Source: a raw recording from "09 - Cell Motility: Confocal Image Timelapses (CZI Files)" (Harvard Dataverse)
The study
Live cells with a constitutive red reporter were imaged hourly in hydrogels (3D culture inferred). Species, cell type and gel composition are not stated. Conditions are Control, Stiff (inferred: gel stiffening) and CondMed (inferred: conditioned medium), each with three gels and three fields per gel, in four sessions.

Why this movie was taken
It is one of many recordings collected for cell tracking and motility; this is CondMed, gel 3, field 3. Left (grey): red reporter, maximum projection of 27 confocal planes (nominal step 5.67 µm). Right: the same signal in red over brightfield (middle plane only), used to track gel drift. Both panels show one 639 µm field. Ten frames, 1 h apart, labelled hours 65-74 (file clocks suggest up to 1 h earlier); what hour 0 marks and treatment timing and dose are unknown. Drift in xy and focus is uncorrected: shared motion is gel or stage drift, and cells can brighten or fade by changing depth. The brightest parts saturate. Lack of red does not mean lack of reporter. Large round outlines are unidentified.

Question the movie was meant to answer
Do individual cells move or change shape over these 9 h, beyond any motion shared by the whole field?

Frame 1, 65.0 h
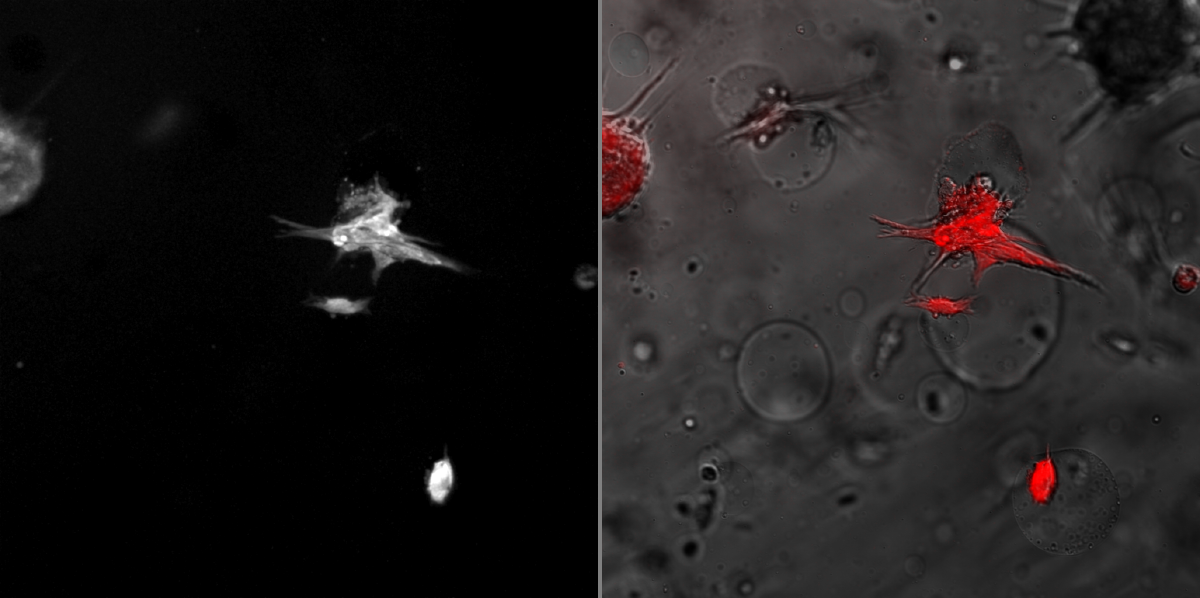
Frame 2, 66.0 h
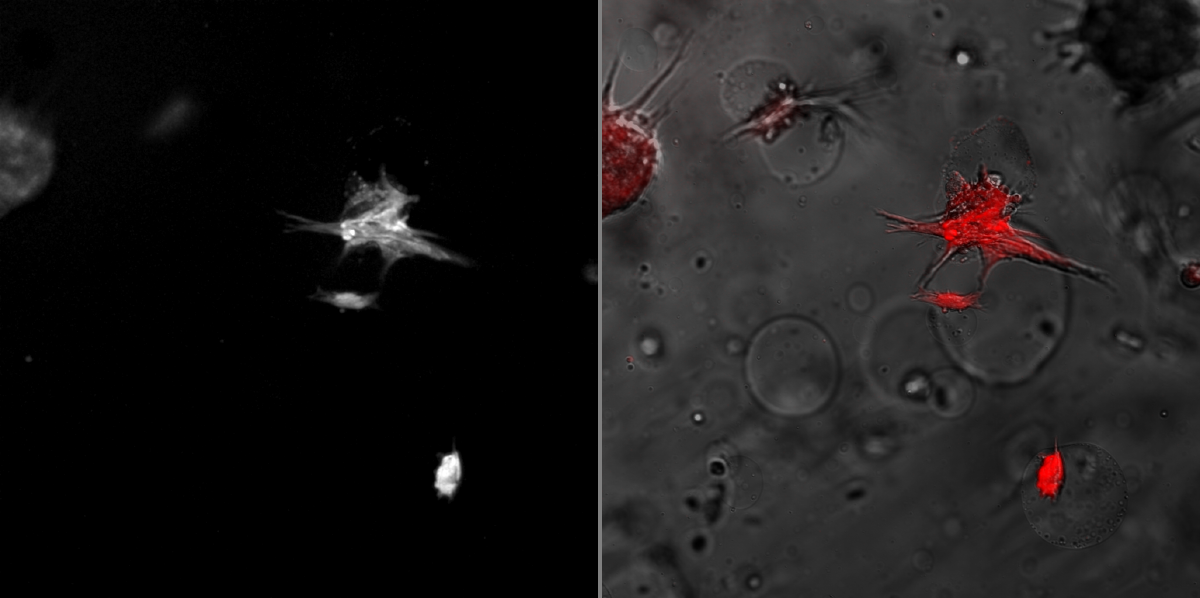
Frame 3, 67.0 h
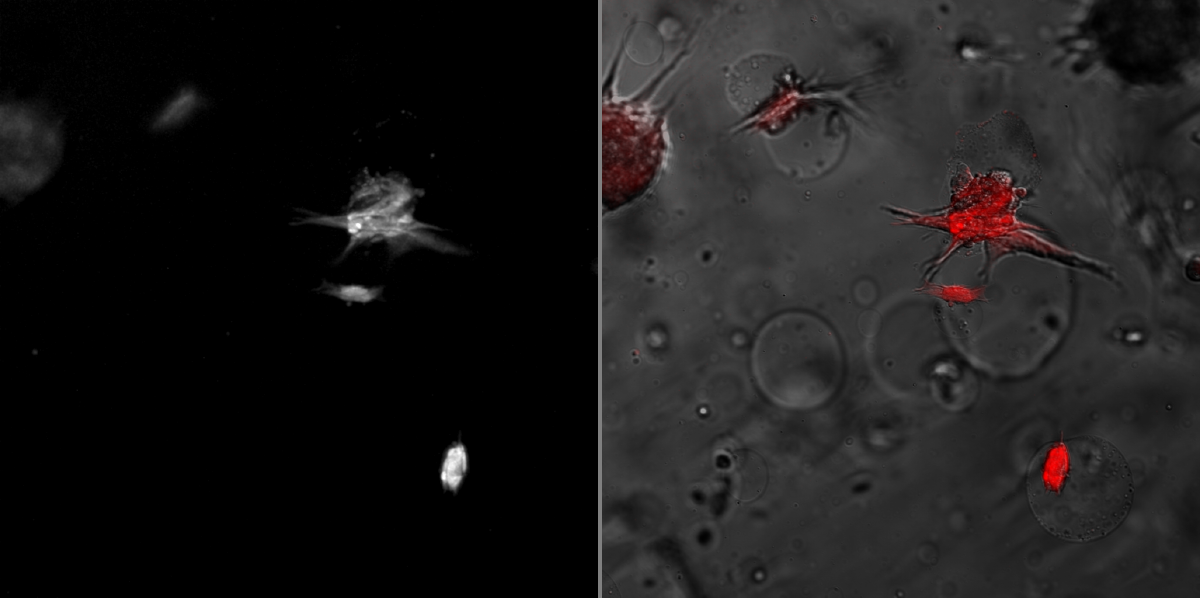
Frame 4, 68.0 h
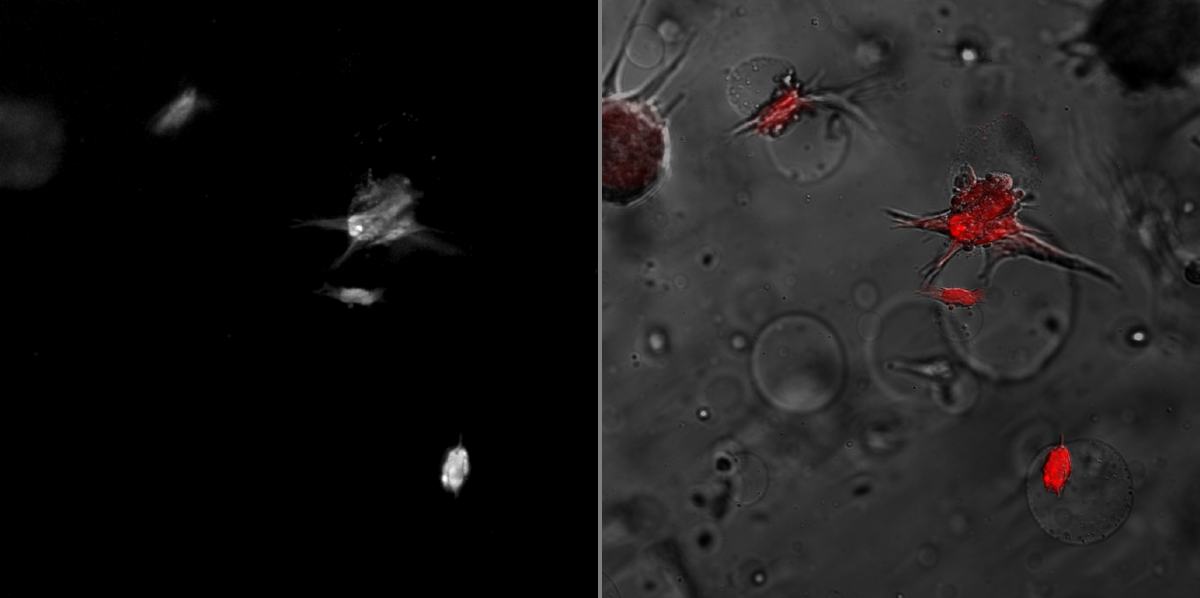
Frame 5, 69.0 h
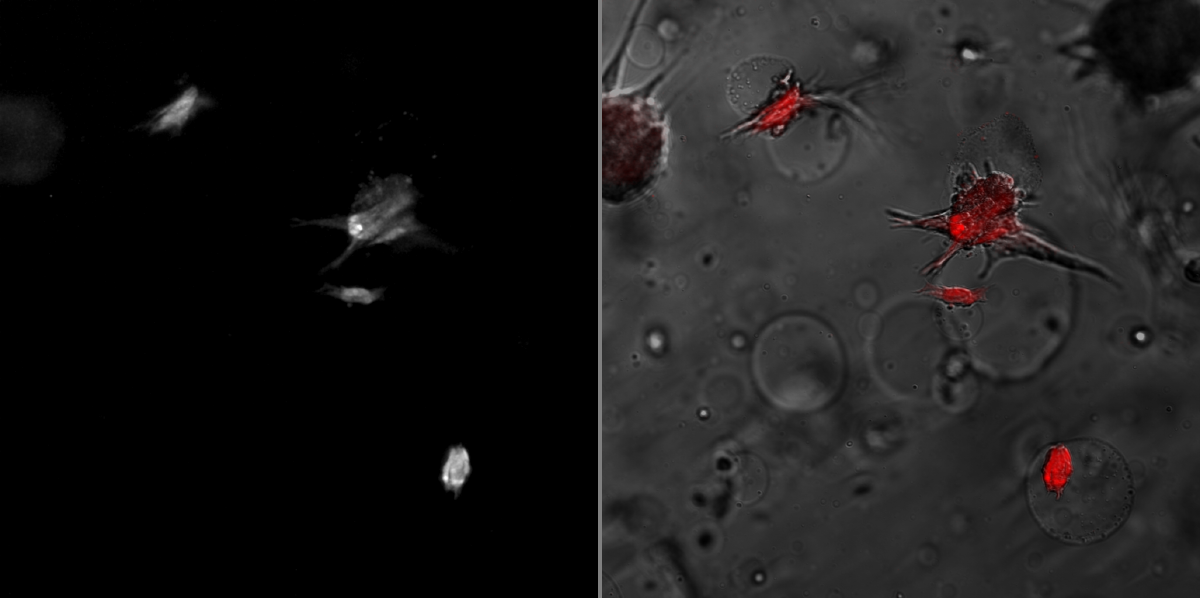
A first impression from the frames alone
Reporter falls while the same cells stay visible, even crisp, in the middle brightfield plane: a problem for the depth-shift explanation. Seen: the central body and spindle cell lose most of their reporter by 73-74 h and the compact cell dims late, yet their brightfield outlines remain. The spindle cell's edges look at least as sharp at 73-74 h as early on. Meanwhile the elongated cell brightens strongly. From the background: the reporter panel is a projection of 27 planes at nominal 5.67 µm, and brightfield is the middle plane. Inference: a cell near focus in the middle plane should sit well inside the projected volume, so a modest depth shift should not remove it. This weakens the notes' preferred explanation. Alternatives are genuine cell-specific reporter loss (leakage, reduced expression, bleaching of cells near the focus), changing attenuation by overlying material, a brightfield/fluorescence focus offset, a large brightfield depth of field, or a projection covering less depth than stated. Uniform bleaching cannot explain the brightening cell.

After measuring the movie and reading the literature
Fading cells are probably drifting out of focus
Some cells seem to lose their red label over nine hours while staying visible under ordinary light, but in that view they also slide out of focus, so most of the fading is probably the cells leaving the imaged layer; the raw depth data that would prove it were not available.

The deciding test, intensity against depth for each cell, could not be run because raw stacks were unavailable. What follows narrows the explanation without proving the cause.

All three cells said to fade do fade, and the elongated cell brightens: central body and spindle end at about a tenth of their starting red signal and the compact cell at 28%. Simple bleaching is unlikely, since 26 objects in five other movies dip to a median 0.77 by 69 h and recover to 1.15. Background falls and rises in all six movies, pointing to a shared instrument or medium change.

The claim that spindle edges stay crisp is wrong. Fine processes at 65 h give way to a bright defocus fringe. An alignment artefact in my first sharpness values was found and removed; the fine-detail measure still falls from 0.98 to 0.50, about what one pixel of blur produces. Across seven objects red and brightfield detail change in the same direction, but strongly in only four; the compact cell changes little and two new spots hardly at all. Within the central cluster two arms disappear and one appears, which uniform reporter loss cannot explain, although the appearing arm's brightfield detail barely changes. The outline of the compact cell's sphere also defocuses.

Evidence against my reading matters. Only one of four fading objects, the spindle, clearly blurs in red beyond a dimming control; the edge cluster does so at 72 h but barely at 74 h, the compact cell hardly, and the central body looks sharper because one arm remains. Blur alone keeps nearly all light, so the spindle's loss also requires departure from the imaged layer or optical rejection. Red and brightfield do not change in step early in the spindle and compact cell. Sphere droplets did not give a clean depth scale. In other movies 8 of 10 strongly changing objects agree in direction, but the overall correlation is weak.

Could processing have produced it? Yes. A maximum projection discards depth and turns axial movement into fading; alignment is not the cause, since the fading is visible in raw frames. A projection truly 147 um deep and centred on brightfield should have retained these cells, so the explanation requires a thinner or offset effective depth. The record calls the step nominal and says effective depth varies, but neither was measured here.

The nearest opened paper, PMC5943362, documents 40 um of z movement over a day; PMC11456528 documents confocal loss with depth. Nothing biological is left as new. The claim covers this field's counted objects; its practical message is not to read brightness here as reporter level.

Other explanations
Cell-specific reporter loss or leakage: about 8% as main cause for central and spindle, about 25% contributing in the compact cell. For: compact and central red do not blur as they fade. Against: opposite trends in arms of one cluster; spindle exceeds the dim-only control.

Photobleaching: under 3%. Against: 26 objects in five other movies have median 0.77 at F5 and 1.15 at F10; the elongated cell brightens. Bleaching restricted to cells near focus is less firmly excluded.

Session-wide laser, gain or medium change: real, secondary. Background falls then rises in 6 of 6 movies; cannot give opposite trends in one field.

Attenuation by overlying material: contribution possible, untested. Dark halos in the background surround dense clusters; shadowing would not by itself refocus brightfield.

Brightfield/fluorescence focus offset: compatible with drift and not separable from a thin stack without CZI data.

Each cell moving in z by itself: cannot be excluded per cell; the sphere outline defocusing with the compact cell favours shared motion.

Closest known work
Nearest: PMC5943362 (opened). Stage moved 40 um in z over 24 h of live imaging with temperature deliberately varied by 3 C; brightfield was used to hold focus. Same: hours-long z drift readable in brightfield. Differs: yeast in a microfluidic device, drift corrected, no apparent reporter loss studied.

PMC11456528 (opened): up to about 70% signal loss with depth in confocal stacks of glioblastoma clusters. Same: depth mimics signal loss. Differs: immunostained clusters, no time series.

PMC11355451 (abstract opening only): time-lapse frame alignment.

Left as new: nothing of biological interest; only the specific caution for this dataset.

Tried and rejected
Sub-pixel alignment for brightfield sharpness: rejected, interpolation made frame 6 look sharp and shifted frames soft; redone with whole pixels for the main movie only.

Sphere droplets as a depth ruler: rejected. Rim bin falls steadily, and bins 3 and 9 px rise to F9-F10 as expected, but bins 15, 21 and 33 px are sharpest at F1, against a simple walk up the sphere.

Red blur as a general drift test: unhelpful in 3 of 4 fading objects. Right and left arms appear sharper than dim-only controls (0.235 against 0.187-0.252; 0.415 against 0.197-0.215); the upper core is above control at F8 and below at F10; boxes contain near-empty background or other structures late.

Cross-object correlation: 28 objects elsewhere rho 0.38, p 0.046, not independent and interpolated; 7 main objects rho 0.75, p 0.052.

Time-course rho after correction: central 0.99, elongated 0.99, spindle 0.92, edge 0.77, A 0.73, compact 0.49, B 0.38. These are smooth trends, so shared trend alone inflates them.

Whole-field sharpness falls 0.472 to 0.392, consistent with field defocus, but mixes depths. No such fall was seen in four of five other movies; other7 fell 0.407 to 0.365 (interpolated).

